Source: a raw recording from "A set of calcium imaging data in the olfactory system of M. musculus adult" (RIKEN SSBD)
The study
In vivo two-photon GCaMP imaging of sensory neuron cell bodies, their axon terminals in olfactory bulb glomeruli, and mitral/tufted cells, comparing activity during nasal airflow and during odors at several dilutions.

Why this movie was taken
It is one recording of many in the collection, an odor trial with valeraldehyde 1:100 (dilution inferred from the file name) in a living, tracheotomized mouse. GCaMP3 (brighter when calcium rises) is in mitral/tufted cells; that these are dendrites in glomeruli is inferred. Artificial sniffing, one cycle per 0.6 s, is also inferred. Both panels show the same 509 x 509 µm field (1.99 µm per pixel). Left: fluorescence in gray. Right: dF/F against the mean of 48-53 s; black no change, red +30%, yellow +80%, white +150% or more, blue -25%, cyan -50%. 88 frames, 0.429 s apart, cover 39.9 to 77.3 s of an 81 s recording. Stimulus times are not recorded; odor onset at about 55 s is inferred from other trials of the series, and offset is unknown. Frames are a 3-frame running mean, blurred, without motion or bleaching correction. Single sniffs cannot be resolved; fast flicker or banding may be aliasing.

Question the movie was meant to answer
Does calcium signal in the field change around the inferred odor time, and if so where, in which direction and for how long?

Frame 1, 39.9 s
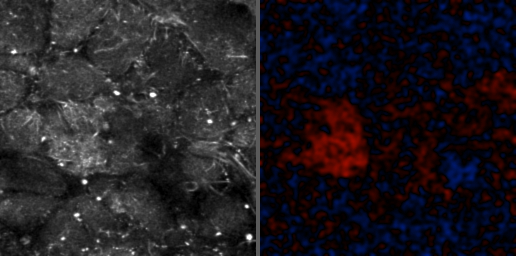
The mitral and tufted cells seen here are the output neurons of the olfactory bulb. Each mitral cell normally sends one apical dendrite into a single glomerulus, where it branches into a tuft and receives glutamate from sensory axons that share one odorant receptor type. Periglomerular and short-axon cells shape that input with inhibition. The GCaMP3 signal fills rounded territories, mostly about 100 µm across and streaked with fine processes, which fits dendritic tufts packed into neighbouring glomeruli. The dark seams between them probably hold unlabelled cells and vessels. Valeraldehyde, an aliphatic aldehyde, should engage only glomeruli whose receptors bind it, so the trial asks which tufts gain or lose calcium.

About 15 s before the inferred odor time, the tufts are not all at a common resting level. One brightly labelled territory holds roughly 8-12% more signal than it will at 48-53 s, filling its outline and stopping sharply at its edge, while a smaller glomerulus across the field sits about 6% below its reference. Such glomerulus-bound differences suggest ongoing activity, perhaps airflow-driven, since in other work airflow alone drives sensory axons in about half of glomeruli [PMC13116878]. Slow drift or a residual earlier response remains possible. Most other glomeruli show only noise-like fluctuations around reference.

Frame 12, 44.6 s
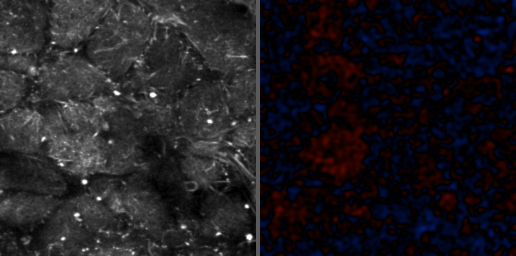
The tufts in the brightly labelled glomerulus do not hold a steady raised calcium level. Their signal falls nearly to reference within about a second, then partly recovers and fades again, with weaker returns near 41.6, 42.9 and 44.6 s. Each clear return fills much the same territory and stops at the same edge, so the shared input to this glomerulus, or local inhibition of it, probably fluctuates. This weakens the earlier idea of slow drift or a residual response as the sole explanation, though the later peaks are lower and some decline may be superimposed.

The roughly 1.5 s spacing is about what 0.6 s sniffs would give when aliased by this frame rate, so sniff-locked drive is plausible but unproven. The dimmer neighbouring glomerulus dips briefly around 41 to 42 s, and tufts elsewhere wander by small amounts. None of these changes persists, so they set the pre-odor variability that an odor response must exceed.

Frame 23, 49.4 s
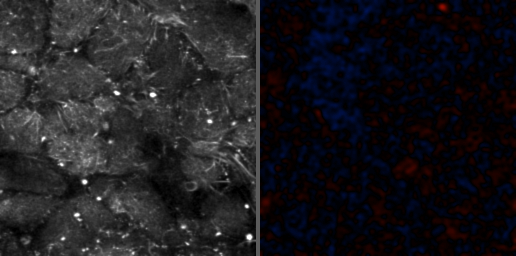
The tufts keep fluctuating around rest, and no sustained response has begun, as expected before the inferred odor time. In the brightly labelled territory, calcium signal falls to reference by 45.5 s and rises weakly again near 45.9 and 47.6 s, by about 3-5%, once more filling much of the tuft outline. With the 44.6 s peak, these keep the spacing of roughly 1.5 s, so they still fit aliased sniff drive without proving it; small sniff-linked movement could share that rhythm.

Neighbouring glomeruli do not simply follow it. The one farther toward the field edge is raised by about 5% at 46.8-47.2 s, when the bright territory is near reference. By 49.4 s this glomerulus and the one between them have dipped together by about 3%. Their tufts therefore probably differ in sensory drive, inhibition or sniff phase, although a small focus shift could contribute to the shared dip. Smaller patches elsewhere, including one near the fibre bundle that reaches about +7% at 45.9 s, fade quickly.

The apparent quieting after 48 s is partly built in, because these frames belong to the reference window.

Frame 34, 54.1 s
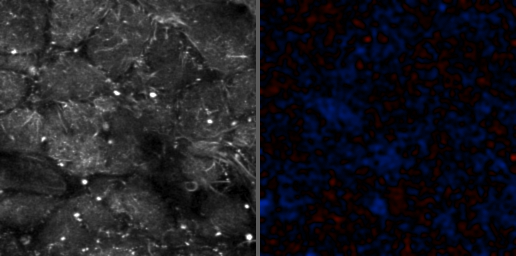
The tufts are still wandering around rest at 54.1 s, and no odor response has emerged, which fits the inferred onset near 55 s.

The brightly labelled territory does not act as one unit here. At 49.8-50.2 s its half next to the dark seam dips by 3-4%, then the opposite half rises to about +5% at 50.6 s and the dim neighbouring glomerulus to about +3%. By 52.4-52.8 s the pattern has roughly reversed. Earlier notes treated this territory as a single glomerulus, but it may hold two, or groups of tufts with different drive or inhibition. The differences are only a few percent, so this remains a suggestion.

From 53.2 to 54.1 s, calcium signal falls by about 2-5% in the half away from the seam, the dim neighbour and a few patches elsewhere. Less sensory drive or more local inhibition could explain this, and so could a small focus shift. The dip is about as faint as the one at 49.4 s, so it does not yet stand out from pre-odor variability. It would have to deepen or persist to count as suppression.

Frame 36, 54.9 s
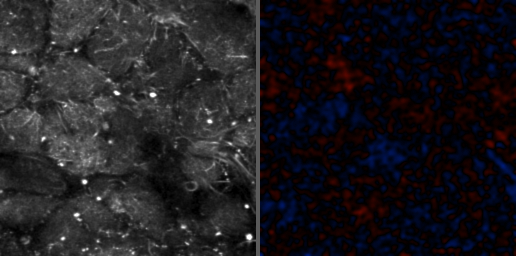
The tufts reach the inferred odor time with small, mixed changes and no clear odor response. The weak calcium dip, 2-5%, persists for about a second in the dim neighbouring glomerulus and in the half of the bright territory away from the dark seam. At 54.5 s it also reaches the seam-side half, which is back near reference by 54.9 s. This weakly supports the idea that the two halves have different drive or inhibition.

Across the border from the dipping half, part of the adjacent glomerulus gains a little calcium at 54.5 s and slightly more at 54.9 s. Early sensory drive there, with lateral inhibition next door, is possible, but both changes are within pre-odor variability, and the running mean makes neighbouring frames share data. A thin dip also appears along a fibre in the bundle. The field as a whole has not shifted, so only a local movement of that fibre, or a real calcium fall in it, could explain this. Only growth or persistence over the next seconds would make any of these an odor response.

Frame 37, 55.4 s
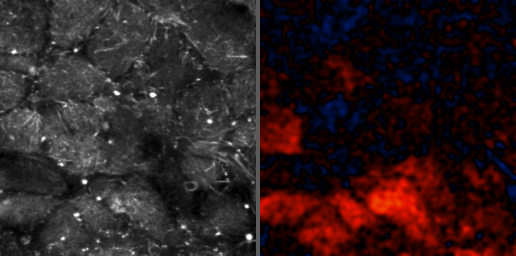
The tufts now respond, and the timing fits the inferred odor onset near 55 s. Calcium jumps within one frame step in several glomeruli beyond the dark seam, by about 15-30% and to nearly +40% in the core of the strongest, whose tuft also brightens in the raw fluorescence. The glomerulus on the far side of the brightly labelled one gains about 13% and stops sharply at their shared border. Valeraldehyde probably activates the receptors feeding these glomeruli, so sensory axons release glutamate onto the tufts. Unequal gains could reflect receptor affinity, inhibition or labelling. The running mean blurs the exact onset and any order between glomeruli, and the true fractional changes are probably larger because detector offset is included in the baseline.

The brightly labelled territory stays near reference, with a faint dip still in the half away from the seam. The dim neighbour's dip has faded, which weakens suppression there, and the small rise across the border has hardly grown. The weaker gain spreading into the dark gap may be out-of-focus light over a low baseline.

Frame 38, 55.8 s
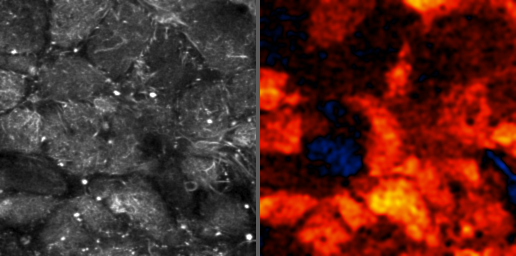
The odor response recruits a second, later set of tufts. Calcium was still near reference at 55.4 s in small territories at opposite field edges, in tufts around the fibre bundle and in a dim band beside the brightly labelled territory. It now reaches about +35 to +50% at the field edges, +33% in the band and +23% in the glomerulus by the bundle and in a spindle-shaped tuft. Raw fluorescence brightens in several of these places. The early responders beyond the dark seam keep rising, the strongest to about +55%, with a core near +70%. Later sets may have lower receptor affinity, a different sniff phase or slower release from inhibition, although the running mean blurs these latencies to about a frame. Weak gain between territories may be scattered light or neuropil.

Calcium in the seam-side half of the brightly labelled territory drops by only about 5%, hardly more than the earlier dips, but in a more compact patch, while the outer lobe of the other half rises by about 10%. Because its neighbours rise, a uniform focus shift is unlikely. Lateral inhibition through periglomerular and short-axon cells is plausible, as is loss of ongoing sensory drive. Persistence must confirm it. The thin dip along the fibre could be local movement.

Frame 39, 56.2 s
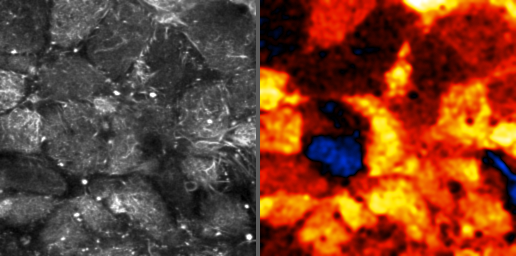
The odor response strengthens and broadens, and several later tufts overtake the early ones. The small territories at opposite field edges reach roughly +75 to +115%. The band beside the brightly labelled territory reaches about +70%, and the spindle-shaped tuft and the glomerulus by the fibre bundle about +55%, also brightening in raw fluorescence. The strongest early responder beyond the seam is still rising, to about +70%, but in a smaller step than before, so its drive may already be slackening or meeting inhibition. Later tufts may still be summing input over sniffs, though the running mean stretches any rise and fall. A glomerulus near the upper edge joins at about +30%, while others stay below 10%, so even this fairly concentrated odor leaves a pattern.

The dip in the seam-side half deepens to about -10%, with a core near -13%, and fills a sharply bounded patch. That exceeds its pre-odor dips of about 4% and supports real suppression. This tuft fluctuated before the odor, so inhibition or reduced sensory drive is probably removing ongoing calcium entry, letting resting calcium fall as neighbours rise.

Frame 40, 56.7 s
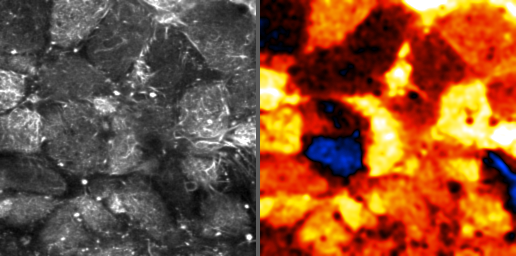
The tuft population is now splitting in time: late-recruited glomeruli keep gaining calcium while the strongest early responder already loses it. The glomerulus by the fibre bundle rises from roughly +55% to +100%, filling its territory to sharp borders and brightening in raw fluorescence. The band climbs to about +105% and the spindle-shaped tuft to +85%, and the small edge territories reach +105 to +145%, close to the top of the scale. Glomeruli along the upper edge gain more weakly, to about +40 to +50%.

Beyond the dark seam, the strongest early responder falls from about +70% to +55%. Simple saturation would give a plateau, so recruited inhibition, adapting sensory input or sniff phase fits better; the running mean cannot separate these.

The suppressed patch holds near -11% with almost the same outline, so inhibition or lost drive is being sustained for now, while the outer lobe of the same bright territory is raised by about 20%. Several dark neighbours still barely respond, so recruitment remains glomerulus-specific.

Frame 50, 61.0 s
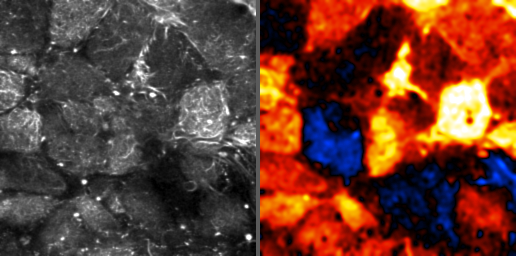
The odor response now separates into sustained, fading and lost tufts. The strongest early responder beyond the dark seam drops to about +20% by 57.5 s and is back at reference from 59.7 to 61.0 s; only tissue toward the dim gap beside it slips about 5% below. A fall this fast, while neighbours stay active, argues against odor offset. Delayed inhibition, or sensory axons that fire early and then adapt or enter depolarization block, fits better. In other work, tufts with the most sensitive input often respond less as odor drive grows, which inhibition could explain [PMC11908152].

The glomerulus by the fibre bundle instead climbs to about +125% by 57.5 s, its brightest parts at the top of the scale, and stays there, so its receptors are probably still driven. The spindle-shaped tuft holds near +100%, while the band fades to about +70% and the edge territories to +65 to +100%. The glomerulus below the bundle falls to near reference.

Suppression in the seam-side half reaches about -15% and spreads into the outer lobe of the other half, which swings from about +20% to -8%; the portion facing the band stays near reference. The parts of this bright territory therefore differ in timing. The widening dip along the fibres, about -15%, could be movement, since the field has crept sideways by under 1 µm, or real suppression.

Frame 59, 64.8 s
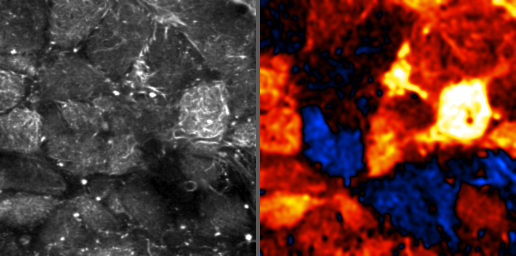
The tufts are now adapting at different rates, with no collective drop that would mark odor offset. The glomerulus by the fibre bundle stays near +125%, with up to a third of its area at the top of the scale, which may hide small changes. GCaMP3 usually decays within about a second [PMC4630588], so tufts this bright almost 10 s after onset probably still receive sensory input. The spindle-shaped tuft weakens only slightly, to about +87%, whereas the band falls from about +70% to +50%, the upper-edge territory from about +100% to +50%, and several weaker responders fade. Bleaching could contribute to the fading but would not give such unequal rates; adapting sensory axons or building inhibition fits better.

Suppression also changes shape. The strongest early responder now slips below reference, to about -8%, and the decrease widens into the dim gap, probably partly through lost scattered light. Losing more than its odor gain suggests that ongoing activity there is being removed as well. In the brightly labelled territory, the portion facing the band stays close to reference from 62.3 s, while the seam-side half and the outer lobe hold near -10 to -12%. Inhibition or lost drive is therefore acting on only part of it.

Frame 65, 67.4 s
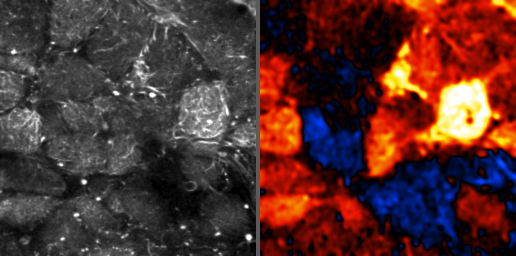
The tufts hold the same split between sustained excitation and suppression about 12 s after the inferred onset. Fading is gradual and shows no abrupt shared fall that would mark odor offset. The glomerulus by the fibre bundle remains near +125%, with slightly less of its interior at the top of the scale by 67.4 s. The spindle-shaped tuft, near +82%, and the band, near +45%, change little, so their sensory drive probably continues. The elongated responder near the opposite field edge slips from about +53% to +42%, and weak responders along the lower edge also fade, perhaps through adapting axons or growing inhibition. Bleaching could add to the slow losses, but not to the slow gain in the tissue beside the spindle-shaped tuft, which creeps up to about +35%.

Suppression is still uneven. In the brightly labelled territory, the seam-side half fluctuates between about -7 and -12%, the portion facing the band lies near reference, and the outer lobe stays near -13%. The early responder beyond the seam slips a little further, to about -10%. These suppressed tufts are therefore not recovering together, as they might if one shared inhibitory signal were ending.

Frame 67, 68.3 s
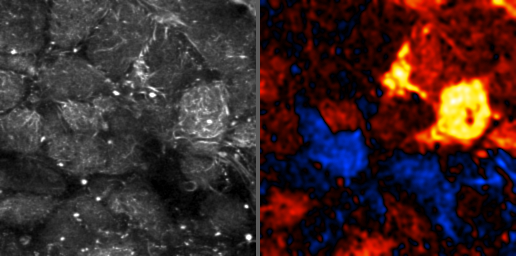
Many excited tufts now lose calcium together, the first collective fall in this trial, so the odor has probably ended about 12 to 13 s after the inferred onset. The band and the field-edge glomerulus opposite the fibre bundle drop from about +43% to +5-7% between 67.4 and 68.3 s, and the edge tuft dims in raw fluorescence. Several weaker responders also fall. Such a drop fits lost sensory drive followed by GCaMP3 decay; bleaching is too slow to explain it.

The glomerulus by the fibre bundle falls only from about +125% to +90%, and the spindle-shaped tuft to +70%, perhaps because they bind lingering odor or clear calcium more slowly.

The portion of the brightly labelled territory that faces the band instead rises to about +15%, as does a patch at the lower edge. Release from inhibition is plausible. The seam-side half stays near -14% and the outer lobe near -10%. Beyond the seam, the strongest early responder turns from -10% to slightly above reference, while the dim gap stays below it. These opposed changes argue against a uniform focus shift.

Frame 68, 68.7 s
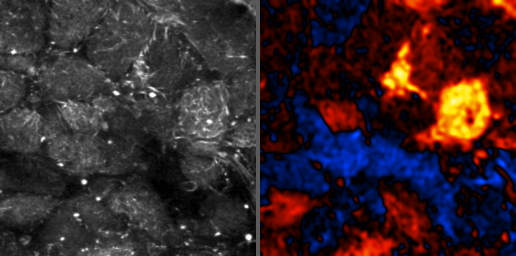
The tufts keep losing calcium together, which strengthens the case that the odor has ended. The glomerulus by the fibre bundle falls further, to roughly +67%, and its fall is patchy, so its dendrites may differ in remaining drive or calcium clearance. The spindle-shaped tuft loses less, to about +60%, while weaker responders around both slip toward reference.

The decline now carries some tufts below rest. The band, excited until a second ago, reverses to about -8%, and with the dark glomerulus on the other side of the brightly labelled territory it joins the seam-side half, near -13%, in one broad zone of decrease that reaches the dim gap. A slight decrease also appears in a glomerulus near the upper edge. Lingering inhibition, or sensory axons left less active after the odor, could pull a tuft from excitation to below rest this fast; part of the spread over dim tissue is probably lost scattered light.

Other tufts oppose this trend. The portion facing the band stays near +17%, and the tuft beyond the seam, beside the dim gap, rises to about +10%, more than +30% in its brightest spots, possibly rebounding from inhibition. Shared movement or bleaching would not easily give such opposite changes. The running mean still blurs their timing.

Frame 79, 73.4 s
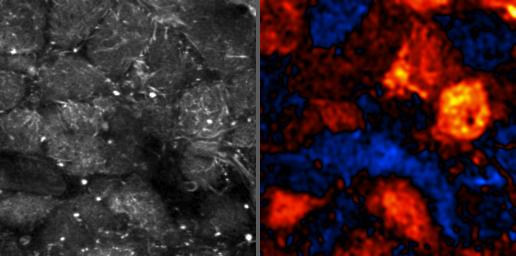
The tufts now show a clear off-response, a new rise after the odor has probably ended. The tuft beyond the dark seam, beside the dim gap, climbs from about +10% to +30%, and to +50% in its brightest spots, by 72.6 s and brightens in raw fluorescence, then eases slightly. Its outline covers more than 90% of the strongest early responder, which lost its gain and was suppressed during the odor, so it is very probably the same tuft. Its sensory axons may be recovering from depolarization block as odor thins back into their firing range; release from inhibition is also possible.

The glomerulus by the fibre bundle declines slowly, to roughly +45%. That is much slower than GCaMP3's usual decay, so lingering odor or persistent firing probably still drives it. The spindle-shaped tuft also falls, to about +37%, whereas the tissue beside it, which had dropped at odor end, regains from about +12% to +22%.

Suppression eases in the seam-side half of the brightly labelled territory, to about -8%, and its outer lobe rises just above reference. The decrease lasts longer in the band and the dim gap, near -10%. A corner glomerulus also slips slightly below reference from about 70 s, so inhibition or reduced sensory drive outlasts the odor in places.

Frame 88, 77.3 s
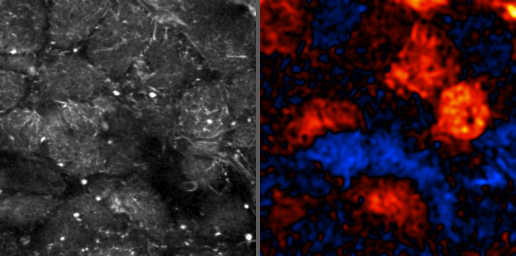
The tufts are slowly relaxing but have not returned to rest about 22 s after the inferred onset and roughly 9 s after probable odor end. The off-responding tuft fades from about +30% to +15% by 76.9 s, with a small upturn to +20% at 77.3 s, and the weaker responder at the field edge on the same side of the seam drops from about +24% to +6% after 75.2 s. Rebound drive there is therefore probably transient. The glomerulus by the fibre bundle declines only to about +33%, so lingering odor or persistent firing remains likely.

The brightly labelled territory splits more sharply. In the half away from the seam, calcium reaches about +15 to +20%, more than +30% in the brightest parts, and the gain spreads into the outer lobe, which climbs from about +7% to +22%. The seam-side half sinks again from about -8% to -14%. The easing noted there at 73.4 s was thus temporary. Opposite changes across a sharp border favour separate drive or inhibition over bleaching, possibly with two glomeruli here. The band stays near -10%, and the corner glomerulus recovers to near reference.

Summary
Sensory axons sharing one receptor type drive mitral/tufted dendrites in each glomerulus, while local interneurons shape the output through inhibition. From 39.9 to 54.9 s, the tufts fluctuated by up to about 12%, mainly in one brightly labelled territory, where a 1.5 s rhythm fits aliased sniffs. At 55.4 s calcium jumped in several glomeruli, and by 55.8-56.7 s more had joined, some gaining 100% or more. Part of the brightly labelled territory instead fell to about -10 to -15%. The responses then diverged. The glomerulus by the fibre bundle stayed near +125% until about 67 s, others faded slowly, and the strongest early responder peaked near +70%, was back at rest by about 59.7 s and reached -10% by 67.4 s. Excited tufts fell together at 67.8-68.7 s, suggesting odor end, and the band beside the bright territory went from +43% to below rest. Afterwards the early responder rose again, to about +30% at 72.6 s, and some suppression and excitation lasted to 77.3 s. Receptor tuning, adaptation and inhibition probably combine to produce this diversity, but calcium in the tufts alone cannot separate them.

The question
Yes, calcium changes around the inferred odor time, in both directions. The contrast between 54.9 s and 55.4-56.7 s shows this clearly. Gains were strongest by the fibre bundle, at the field edges, in the spindle-shaped tuft and in the band beside the brightly labelled territory, at about +85 to +145%. Many lasted about 12-13 s; the glomerulus by the bundle was still near +33% at 77.3 s. Decreases in the brightly labelled territory emerged at 55.8-56.2 s and persisted, unevenly, to the end, while those beyond the seam came later and reversed after odor end. Decreases were only about 10-15%, though larger than the pre-odor dips of about 5%. Two repeat trials in the same field show the same onset, places, directions and fall at 67.8-68.7 s, so the response is reproducible. Duration is only partly answered: stimulus times are unrecorded, and the recording shown ends before full recovery. Without a blank trial, valeraldehyde cannot be proven as the cause.

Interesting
1. The brightly labelled territory splits at 77.3 s, one half at about +15 to +20% and the other near -14%, and the repeats split it too. It probably holds two glomeruli, since sensory input is mixed within only about 5% of glomeruli in normal mice [PMC6265328]; tufts of one glomerulus under different inhibition remain possible (moderately sure). A z-stack with labelled sensory axons, or sparse dye filling of mitral cells, would test this.

2. The strongest early responder goes from excitation to suppression, then rises after probable odor end. Over 90% of its area takes part in all three phases, and both repeats show the sequence, so it is very probably one tuft (sure of the sequence). Sensory axons could enter depolarization block and recover, or inhibition could rise and release (mechanism a guess). In other work, sensitive mitral/tufted glomeruli often respond less at high concentration, consistent with inhibition [PMC11908152]. Imaging sensory terminals across dilutions, and blocking GABA receptors locally, would separate the two.

3. The glomerulus by the fibre bundle outlasts most neighbours by about 9 s, far longer than GCaMP3's usual decay; the spindle-shaped tuft also persists, more weakly. In the repeats the bundle glomerulus ends at about +23% and +61%, so the persistence is repeatable but varies in size. Its receptors may bind lingering odor, or its cells may keep firing (persistence sure, cause unsure). Measuring odor with a photoionization detector while imaging sensory terminals and recording spikes would help.

